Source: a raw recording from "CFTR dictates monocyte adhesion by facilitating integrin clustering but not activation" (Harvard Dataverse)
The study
The authors ask what part the CFTR channel, which is mutated in cystic fibrosis, plays in monocyte adhesion. The flow-chamber recordings cover three experiment days, with or without the chemokine CCL2 and with 0, 10 or 50 uM CFTR inhibitor.

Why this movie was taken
It is one of several fields with CCL2 and no inhibitor, for comparison with the other conditions. The cells are monocytes of unrecorded source (human blood monocytes elsewhere in the study). The paper describes a chamber coated with P-selectin and ICAM-1. Single panel, transmitted light with DIC-like relief; nothing is fluorescent, so integrins cannot be seen. Dark bands at top and bottom appear to be channel walls. Flow runs right to left (inferred from motion). About 0.97 um per pixel (inferred), 512 x 512 pixels. 200 frames, 0.3 s apart, 0 to 59.7 s; every third raw frame is shown, so fast movement may be missed. No registration or shading correction. Shear stress and time since flow began are unknown, and no addition during the movie is recorded. 'Rolling' names the assay, not what each cell does.

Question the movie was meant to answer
How do monocytes behave at the coated surface under flow over one minute with CCL2 present and no CFTR inhibitor?

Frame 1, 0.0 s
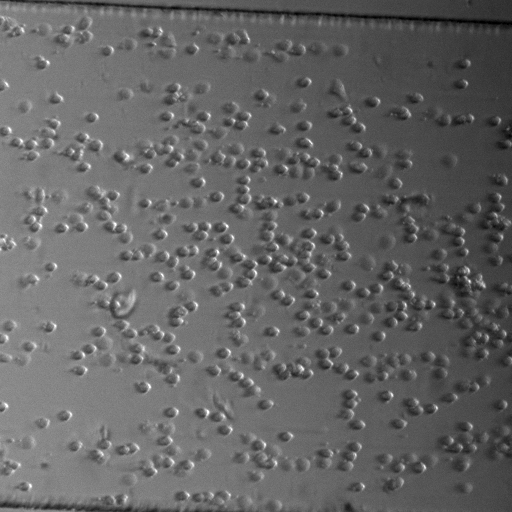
Monocytes in this chamber meet a stripped-down version of an inflamed vessel wall. In vivo, a flowing monocyte is first caught when its PSGL-1 binds P-selectin, in short-lived bonds that let it roll. CCL2 acting through CCR2 then signals from inside the cell to shift β2 integrins such as LFA-1 into high-affinity states and to cluster them, so they grip ICAM-1 and the cell stops against the drag of flow. Other work disagrees about which step needs CFTR: cystic fibrosis monocytes were first described as failing to activate integrins after agonists [PMC8699441], but CFTR-deficient monocytes were later reported to activate integrins normally and fail to cluster them, which still impairs adhesion [PMC13685610]. Here CCL2 is present and CFTR is uninhibited, so this field shows how the intact pathway behaves, as a reference for the inhibitor conditions.

The surface is already heavily populated: several hundred monocytes lie singly or in pairs, short chains and clumps, so capture or settling began before recording. Most are round and compact, with little sign of spreading or crawling shapes. Sharply focused cells probably rest on or near the coating, whereas the blurred discs among them are at another depth, perhaps still suspended. Clusters may reflect cells caught on or beside earlier arrivals, or aggregates formed beforehand. One frame cannot separate arrested, rolling and drifting cells; displacement under the leftward flow will.

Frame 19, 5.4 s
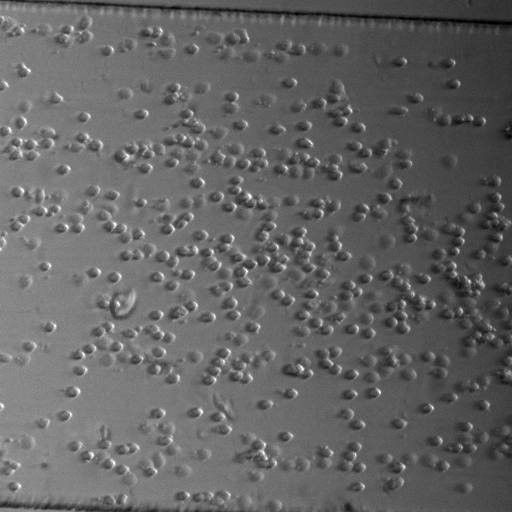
The monocytes divide into held and slowly moving populations, as expected if some bonds hold against flow while others keep breaking and re-forming. Many cells stay put for the full 5.4 s. Others, such as isolated cells near the upper wall, move roughly 8–20 µm downstream, about 1.5–4 µm/s. That slow travel along the surface suggests P-selectin–PSGL-1 rolling, whereas the held cells may have added integrin–ICAM-1 bonds, though arrest this brief cannot identify the bond.

Contact with neighbours also matters. In the central field, one member of a three-cell stack separates between 0.9 and 1.8 s, jumps downstream, then creeps while the other two remain. Lower down, a file of four forms by 5.4 s, probably because arriving cells lodge against held ones. Such contacts could halt cells without integrin activation.

Most blurred discs also stay in place, so my suggestion that they were suspended looks wrong; they may be flattened cells or attached at another depth.

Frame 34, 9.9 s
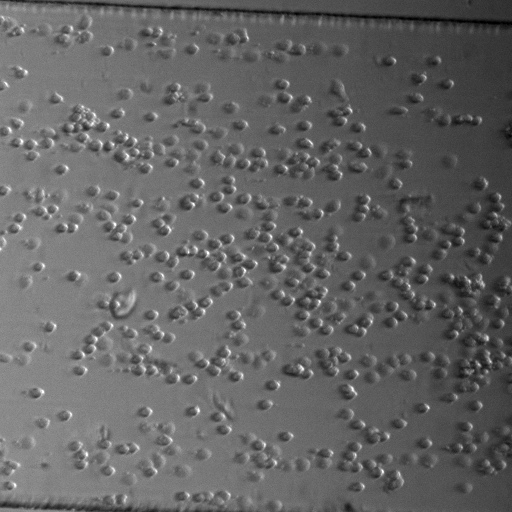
Monocytes arrive here already clumped, and the surface takes one such clump out of fast flow within a fraction of a second. Blurred streaks enter upstream of the upper field at 6.9 s, and by 7.2 s a clump is smeared about 300 µm farther down, so it was probably carried at roughly 1 mm/s. By 7.8 s it sits compact against residents, and from 8.4 to 9.9 s it slides on as a rosette at roughly 15 µm/s. Contact with held cells or new P-selectin bonds could each supply that brake. A nearby row of cells had already shifted onto the resident group by 6.6 s, so the clump did not collect it. Once slowed, the rosette still outpaces most neighbouring singles, as expected if its larger profile catches more drag while few members touch the coating.

Single cells keep both behaviours: those near the upper wall still creep at about 1–3 µm/s, others reach 4–8 µm/s, and many have not moved in 9.9 s. In the lower field, one mover meets a held cell at about 8.4–9.0 s and stays beside it, supporting contact-assisted stopping. Yet the file of four I described has broken up by 7.8 s, so such stops can be temporary and need not mean integrin-mediated arrest.

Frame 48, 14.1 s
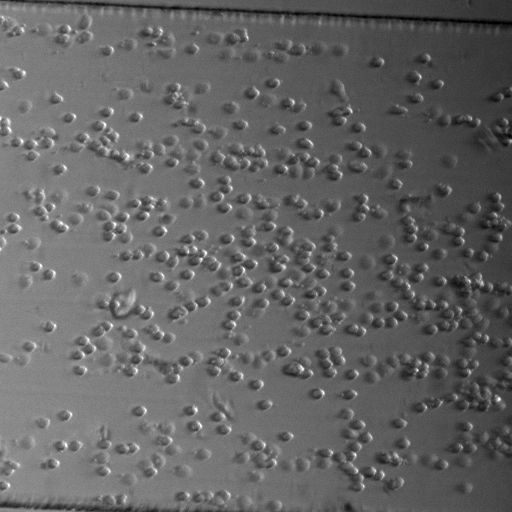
Adhesion is being renegotiated cell by cell, with release, fast travel and recapture within seconds. Below the centre, two overlapping monocytes pull apart: the downstream one works free by about 12.0 s, jumps roughly 14 µm in 0.6 s, then slows to about 4 µm/s, while its partner stays. That probably reflects loss of the last cell–cell or substrate bonds, then new P-selectin–PSGL-1 bonds restoring slow rolling.

Clumps behave similarly. One near the upstream edge travels at about 25 µm/s until 11.4 s, then drops to about 6 µm/s as it runs in among held cells, and several cells remain where it had been. Drag on a clump therefore does not always win; collisions or fresh surface bonds can brake it. The earlier rosette has largely left downstream, while another clump enters from upstream at 13.5 s.

Singles near the upper wall still creep at 1–3 µm/s, so this braking need not involve a field-wide change in integrin activity.

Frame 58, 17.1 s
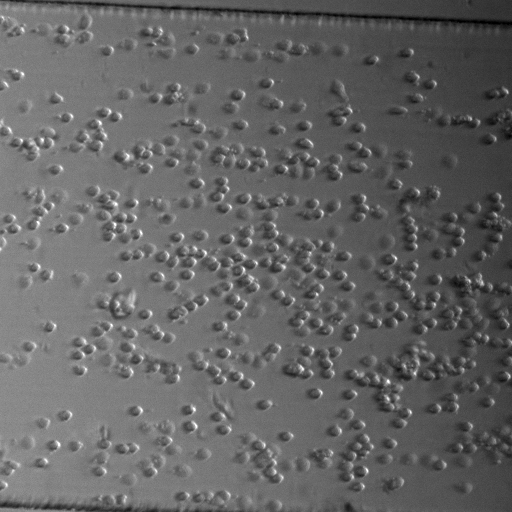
The contest between drag and adhesion plays out here on a multicellular scale. A raft of roughly a dozen or more monocytes comes in from upstream in the lower field at tens of µm/s, then slows at about 14.7–15.6 s as it meets a group already held there. By 16.2 s its lower part smears with rapid motion, and by 16.5 s it has swung downstream, about 30 µm in 0.9 s, before dropping below 10 µm/s. Other cells stay around the held group, and at 17.1 s a string of monocytes joins the slowed part to a single cell that has not moved.

The held cells thus act as anchors, and the raft deforms and partly splits, as expected if its cell–cell contacts are breakable. L-selectin–PSGL-1 bonds could supply them, since they link leukocytes under flow in other systems, but this is a guess. Nearby isolated cells barely move, so their bonds resist the same flow; near the upper wall, one single speeds up to about 6 µm/s while neighbours creep.

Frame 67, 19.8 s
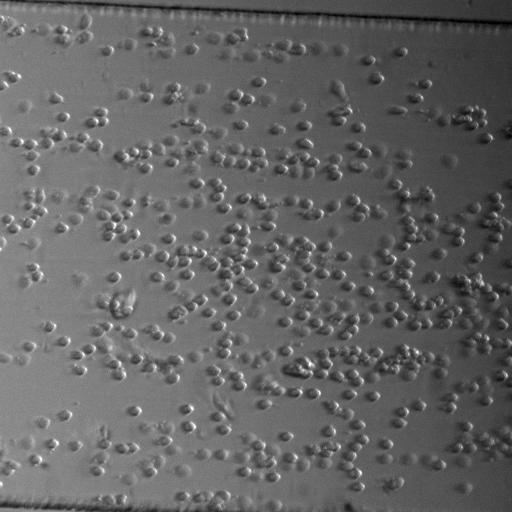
The raft is dismantled by the adherent cells it runs into, so held monocytes act as obstacles that also collect cells. Its lower part lurches about 14 µm by 17.4 s, then creeps until about 18.0 s, gathering into a column probably joined by cells from the group upstream. It then speeds up to tens of µm/s and by 18.9 s drapes over the held clump just downstream. By 19.2 s it has split: some cells line up above, some seem to lodge on the clump, a lower fragment slips past at roughly 40–60 µm/s, and a few tail cells stay behind. Its cell–cell contacts probably give way before the anchors' surface bonds.

The isolated cell in its path keeps its position as the raft brushes past and has a neighbour beside it by 19.8 s. Such resistance fits integrin–ICAM-1 arrest but cannot prove it. Another clump arrives upstream at 18.6 s and is nearly stationary from 19.2 s, packed against held cells, so obstruction alone might brake it. Near the upper wall, two singles still creep at 1–2 µm/s.

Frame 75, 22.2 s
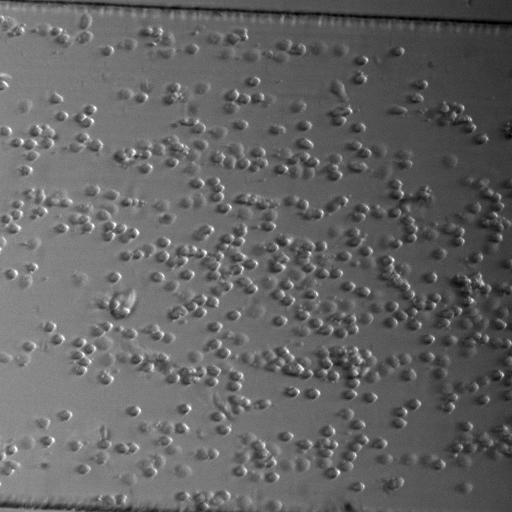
The clump stopped upstream in the lower field was only stalled, so obstruction or reversible bonds explain its pause better than firm arrest. It barely moves until 20.1 s, heaps up against the held row, then advances fastest between 21.3 and 21.9 s, at roughly 30 µm/s, rounding into a rosette. By 22.2 s it has spread again among held cells, with a few singles in its wake. Rounding suggests its cell–cell contacts outlast its weak grip on the coating.

The raft's remnants diverge. Cells heaped on the downstream anchors settle side by side by 20.7 s, perhaps gaining substrate contact, whereas the loose lower fragment travels about 75 µm, averaging some 30 µm/s, past held neighbours that stay put. Below it, a small group releases after 21.0 s and probably jumps about 50 µm in 0.3 s before slowing just past a held single.

Near the upper wall, neighbours still differ: one single rolls at about 6 µm/s, others creep at 2–3 µm/s. Adhesion thus remains an individual property, with no field-wide switch toward arrest.

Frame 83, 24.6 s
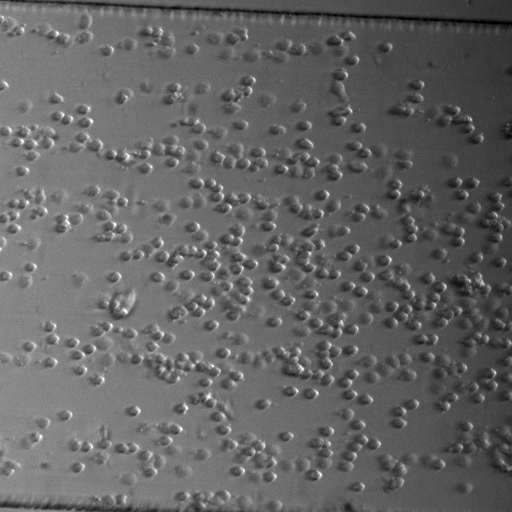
The clump that had spread among held monocytes at 22.2 s was again only briefly checked. It slides over or past the anchor group by 23.1 s, slows to roughly 30 µm/s until 23.4 s, then speeds up again, covering about 170 µm in 2.4 s. It bunches as it meets the next held column and is drawn into a file by 24.3 s, with cells strung out behind. The brightest anchor cells keep their place, so a few well-bonded cells withstand a collision that carries a whole clump by. This strengthens the view that cells inside clumps have little contact with the coating.

Others are braked from fast flow. Near the upper wall, a small group absent from the upstream field at 22.8 s is well inside it at 23.1 s, so it was probably carried at several hundred µm/s. It slows to about 50 µm/s, meets held cells and is nearly stationary from 23.7 s, less than a second after arriving. Beside it, a single rolling at about 7 µm/s ends against an elongated held cell. Isolated neighbours still roll at 3–5 µm/s, so obstruction, P-selectin bonds or integrin activation could each explain these short stops.

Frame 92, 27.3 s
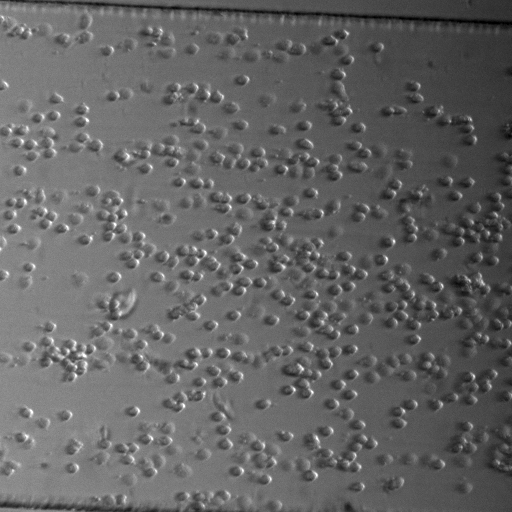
The travelling clump now also carries off monocytes that looked held, so anchoring against collision is limited. It covers about 50 µm by 25.2 s, then creeps at roughly 10–20 µm/s until 26.4 s among several downstream singles, and surges about 20 µm between 27.0 and 27.3 s. Some singles it engulfed have left their former positions, probably dislodged or recruited by cell–cell contacts, while neighbours on its upper and leading sides stay put. That tempers my emphasis on anchors outlasting clumps: surface bond strength, or how directly each cell is hit, probably differs.

Another clump rides onto a held group near the centre at 25.2 s and slides past it; by 26.4 s the group remains but its visitor has gone. Nearer the upper wall, three monocytes release after 25.5 s, travel about 30 µm and line up beside a held pair by 26.4 s, while their former neighbour rolls at about 2 µm/s. Isolated singles elsewhere still hold, fitting arrest without identifying integrins.

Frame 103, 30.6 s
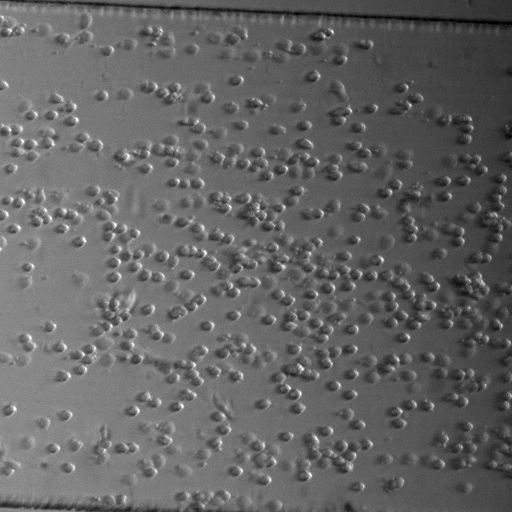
Cohesive clumps continue to outrun their adhesion, while some isolated monocytes beside them hold. The clump that had swept up singles at 27.3 s is gone by 27.9 s, presumably out downstream. That needs about 100 µm/s, suggesting its last surface bonds failed and drag took over. A single just beside its path has not moved by 30.6 s, consistent with stronger bonds or simply no direct hit.

Another clump crosses from upstream near the centre at about 65 µm/s between 28.8 and 29.4 s, then slows to about 45 µm/s, loosening among held cells before regrouping by 30.6 s. Its cell–cell contacts therefore seem deformable yet recoverable. Just below it, monocytes heap onto a resident group by 30.0 s and slide on.

Braking is just as local: nearer the upper wall, part of a clump breaks away, travels about 65 µm by 28.5 s, then creeps at about 4–6 µm/s. It slows where it runs over one of the blurred discs already lying there, so contact with that body could brake it as well as renewed P-selectin bonds. One clump upstream stays put, so clumping alone does not dictate release.

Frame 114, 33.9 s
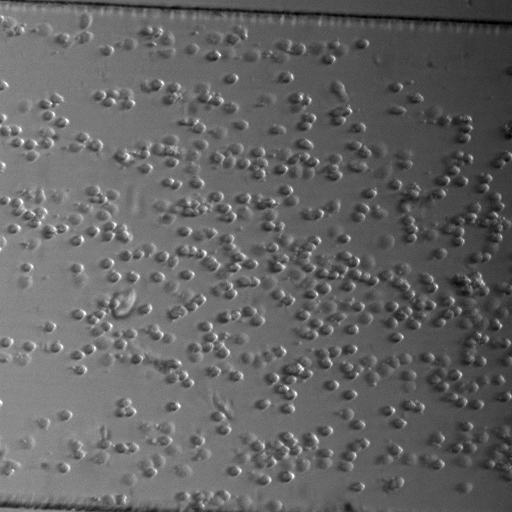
Large-scale stopping here still depends on what monocytes run into. The clump near the centre slows after 31.2 s and nearly stalls against a held group until 32.7 s. It then works loose and covers about 30 µm between 33.3 and 33.9 s, while several cells stay behind. That delay suits gradual rupture of contacts under steady drag better than durable integrin-mediated arrest.

Below it, a small ring of cells edges forward only about 15 µm by 32.1 s, averaging roughly 10 µm/s, and then scarcely advances. It stays draped around a held single that has barely moved since 30.6 s, so one well-bonded cell may be enough to brake several loosely attached ones.

Farther downstream, heaped monocytes gradually shed from a fixed oval body about 25 µm long, exposed by 32.7 s. It is larger than a monocyte, so it may be a spread cell or a non-cellular obstacle, and some of my "anchors" may not be adherent monocytes.

Singles still differ: in a nearby column, one probably rolls about 35 µm while its neighbour holds, suggesting different bond strengths under similar flow.

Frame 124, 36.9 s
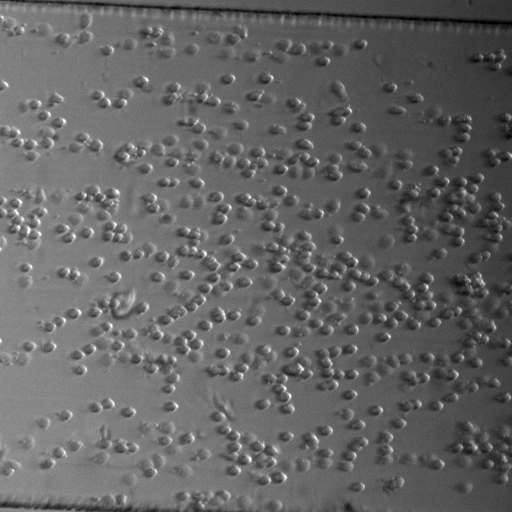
Monocyte clumps are being pulled out into lines as some members hold and others yield to drag, so attachment strength differs even among touching cells. The ring that opened around a held single peels into a curved column by 34.8 s and stacks about 20 µm downstream by 35.4 s. It then barely moves, while the single has kept its place. In the lower field, one member of a trio stays as its partners leave at about 5–8 µm/s, compatible with P-selectin rolling.

A larger group near the lower wall averages roughly 15 µm/s but nearly stalls between 35.4 and 36.3 s, then loosens as it reaches a held pair, so crowding checks it without holding it. In the central field, an oblique file of monocytes lengthens, suggesting that cell–cell contacts keep recruiting cells.

A clump also clears the field just above centre, leaving blurred discs behind; this supports my view that the discs are attached. Upstream, new cells heap among residents by 36.9 s, so any gain in integrin-mediated arrest remains hidden by crowding.

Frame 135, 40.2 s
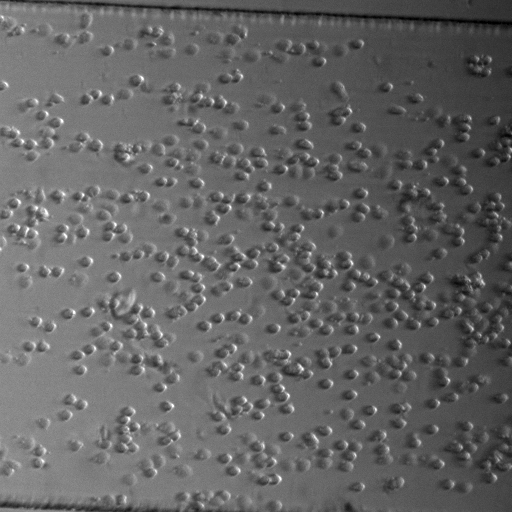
Single monocytes still roll slowly while clumps lurch from one obstacle to the next, so this stretch shows no general shift from P-selectin rolling to integrin arrest. Near the upper wall, several isolated cells creep at only about 1–2 µm/s. Another covers nearly 30 µm in the interval, ending beside a slower neighbour.

In the upstream half, a clump slides off a resident group at roughly 70 µm/s, nearly stalls against held singles from 38.1 to 39.0 s, packs into a rosette and has left by 40.2 s. The singles remain, fitting bonds stronger than the clump's grip.

In the lower field, a loosened group speeds up after 39.0 s to about 50 µm/s; by 40.2 s some of its cells probably stack in a column beside a held pair, with others left behind. Nearby, a trio gathers cells but slows below the fixed oval body, perhaps obstructed. The oblique file I described as lengthening now loses cells at its downstream end, so its growth was reversible.

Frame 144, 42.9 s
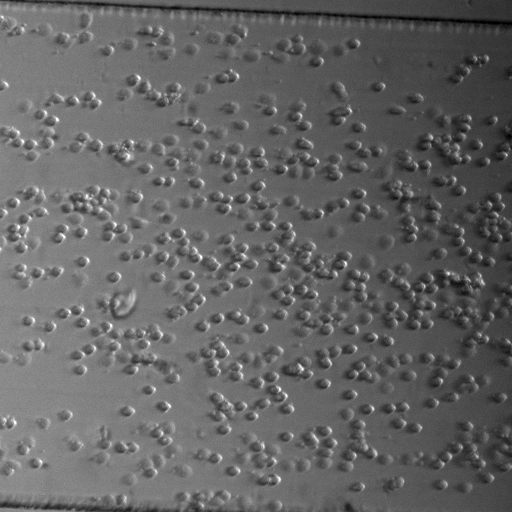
Monocyte accumulation at this surface remains reversible: crowding collects cells, and drag clears them again. In the upstream-lower field's wake, below the fixed oval body, heaped cells slip past from 40.8 s and string out into a short file, while the body itself does not shift. This supports its role as an obstacle rather than a site of stronger adhesion.

The column beside the held pair was equally temporary. Most of its cells have left by 40.8 s and run into a couple downstream, which is displaced about 30 µm and gone by 41.4 s, yet the original pair holds. Above, a clump of about a dozen appears among residents at 40.5 s, runs about 20 µm by 40.8 s and stalls until 41.4 s. It then jumps about 40 µm in 0.3 s and goes on in lurches with near-stops between them, as if a few load-bearing contacts form and break in turn. Those residents stay, suggesting firmer bonds or glancing contact.

Near the upper wall, a compact group loosens into an oblique chain as isolated singles creep at 1–3 µm/s, consistent with P-selectin rolling. No field-wide integrin-mediated arrest is apparent.

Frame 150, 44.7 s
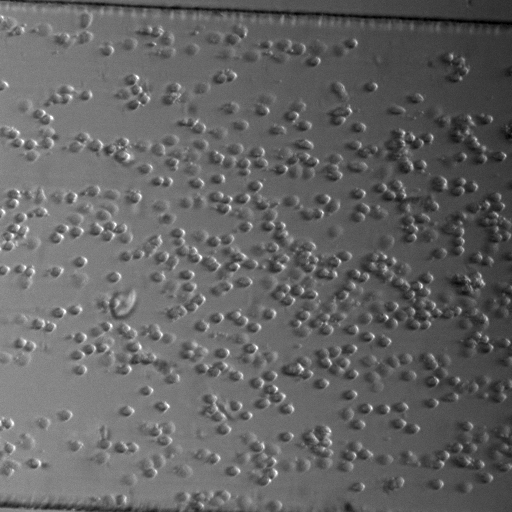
Monocytes joined in one chain can have very different grips on the surface. In the upstream-central field, a chain of monocytes breaks: its leading part pulls away at roughly 55–65 µm/s between 43.5 and 44.1 s, then slows to about 10 µm/s as it packs into a resident group. The trailing rosette does not move, so their shared contacts gave way before its hold on the coating or on underlying cells did.

Above it, a loose clump rounds into a rosette by 43.5 s, then slows to about 20 µm/s and stretches into a column among slower cells. Near the upper wall, the oblique chain curls back into a hook, again fitting flexible, persistent cell–cell contacts.

Downstream, the clump of about a dozen releases after 43.5 s and exits by 44.4 s at roughly 100 µm/s, leaving blurred discs and a few singles that resist drag. Isolated singles near the upper wall still creep at 1–4 µm/s, consistent with P-selectin rolling.

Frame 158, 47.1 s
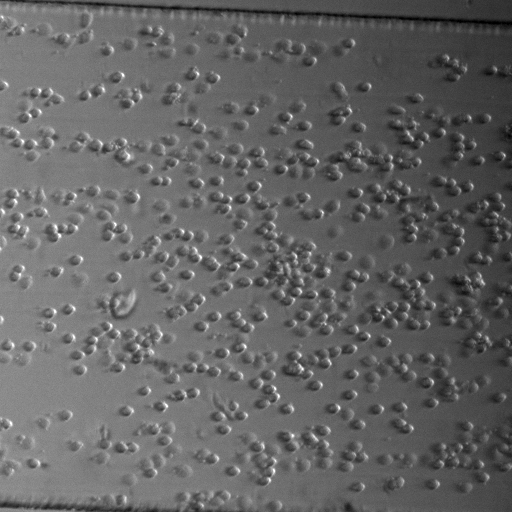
Monocytes keep accumulating where others already sit, but the newcomers seem to be held mostly by contact with residents. Near the centre, a rosette slides about 40 µm by 45.6 s and rides over residents at the edge of a crowded group. By 46.8 s its cells have merged into a dense heap and slowed to roughly 10–15 µm/s. Cells so heaped may barely touch the coating, so this pause is weak evidence for integrin arrest.

Above it, the column of the last note gives way first, covers some 35 µm by 45.9 s, then nearly stalls over residents and is drawn into a file; drag probably pulls on the cells still free. Another group follows from upstream, averaging about 25 µm/s.

The trailing rosette that outlasted its broken chain still does not move, so a clump's grip can be durable. Near the upper wall, a touching pair separates, its members probably rolling at about 7 and 11 µm/s, while neighbours creep at 1–3 µm/s.

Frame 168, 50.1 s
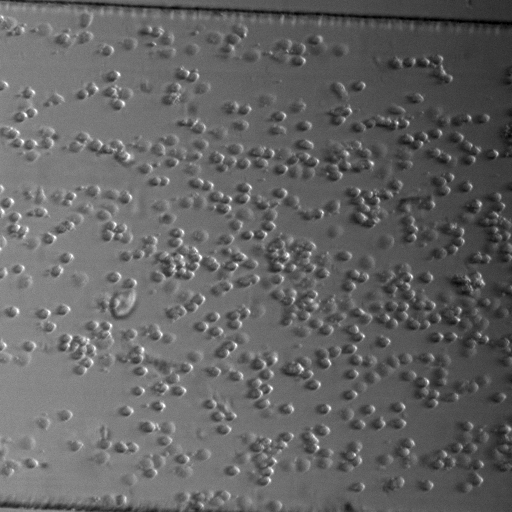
The dense central heap releases almost at once, confirming that its pause was not durable arrest. A clump of about a dozen monocytes pulls away at roughly 65 µm/s by 47.7 s, slows until about 48.6 s, then surges again and packs among downstream singles. From 49.2 s it barely advances. Other cells remain in the original group, so contacts within the heap probably failed before the best-held cells' surface bonds did.

Nearer the upper wall, a compact cluster unfolds: its leading cells run about 50 µm ahead by 49.2 s while the rear moves only a few micrometres, leaving a nearly stationary chain. One or two well-bonded rear cells may tether the rest. Upstream of the centre, a small group slips past a held column at about 50 µm/s and lodges on the next residents.

The durable trailing rosette still holds. Singles near the upper wall range from stationary to rolling at about 11 µm/s, so CCL2 has produced no visible uniform arrest.

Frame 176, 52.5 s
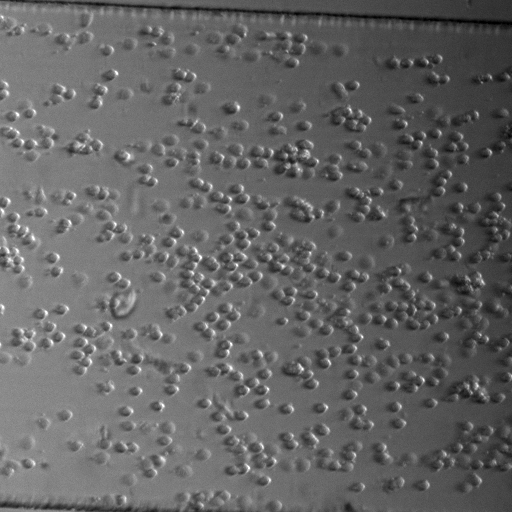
The packed central clump was, again, only checked. It creeps a few micrometres until 50.4 s, then jumps about 75 µm in 0.3 s, roughly 250 µm/s. It almost pauses at 50.7–51.0 s as it meets singles farther downstream, moves on at about 85–140 µm/s and nearly stalls among singles at the downstream edge from about 51.6 s. So sudden a change fits loss of a few load-bearing contacts, with little coating grip behind them, and the pause shows that a few held cells can brake even a freshly released clump.

Upstream of it, the lower part of the crowded central group slides off at up to about 80 µm/s, slows after 51.0 s and feeds into an oblique file of residents by 52.5 s. Heaped cells thus become a chain side by side, perhaps gaining contact with the coating. Above, another group rounds up and halts on a held row at about 20 µm/s on average, so crowding brakes it too.

The durable trailing rosette holds, while a chain near the upper wall splits, its tail pair separating. Singles there still creep at 1–3 µm/s, without general arrest.

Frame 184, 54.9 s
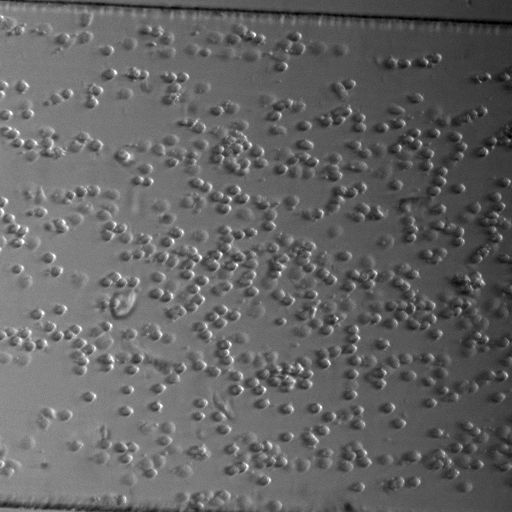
Monocyte clumps still alternate between pauses and release, and cohesion among their cells survives even the fastest travel. In the lower field, the dense clump near the upstream edge lurches about 18 µm between 52.5 and 52.8 s, then nearly stalls among residents until 53.4 s. It breaks away by 53.7 s at probably over 100 µm/s. It stays together over about 180 µm in all and by 54.9 s lies over a resident group, too recently to call arrest. Nearby singles move only a few micrometres or not at all, consistent with firmer surface bonds.

Above the centre, the clump I described as halted at a held row stretches among residents, then advances after 54.0 s at roughly 65 µm/s and re-rounds into a rosette, so its cell–cell contacts flex without all failing. The clump stalled at the downstream edge has left. The durable upstream rosette holds, and a chain near the upper wall creeps at about 1 µm/s, so the contrast in adhesion persists without general integrin-mediated arrest.

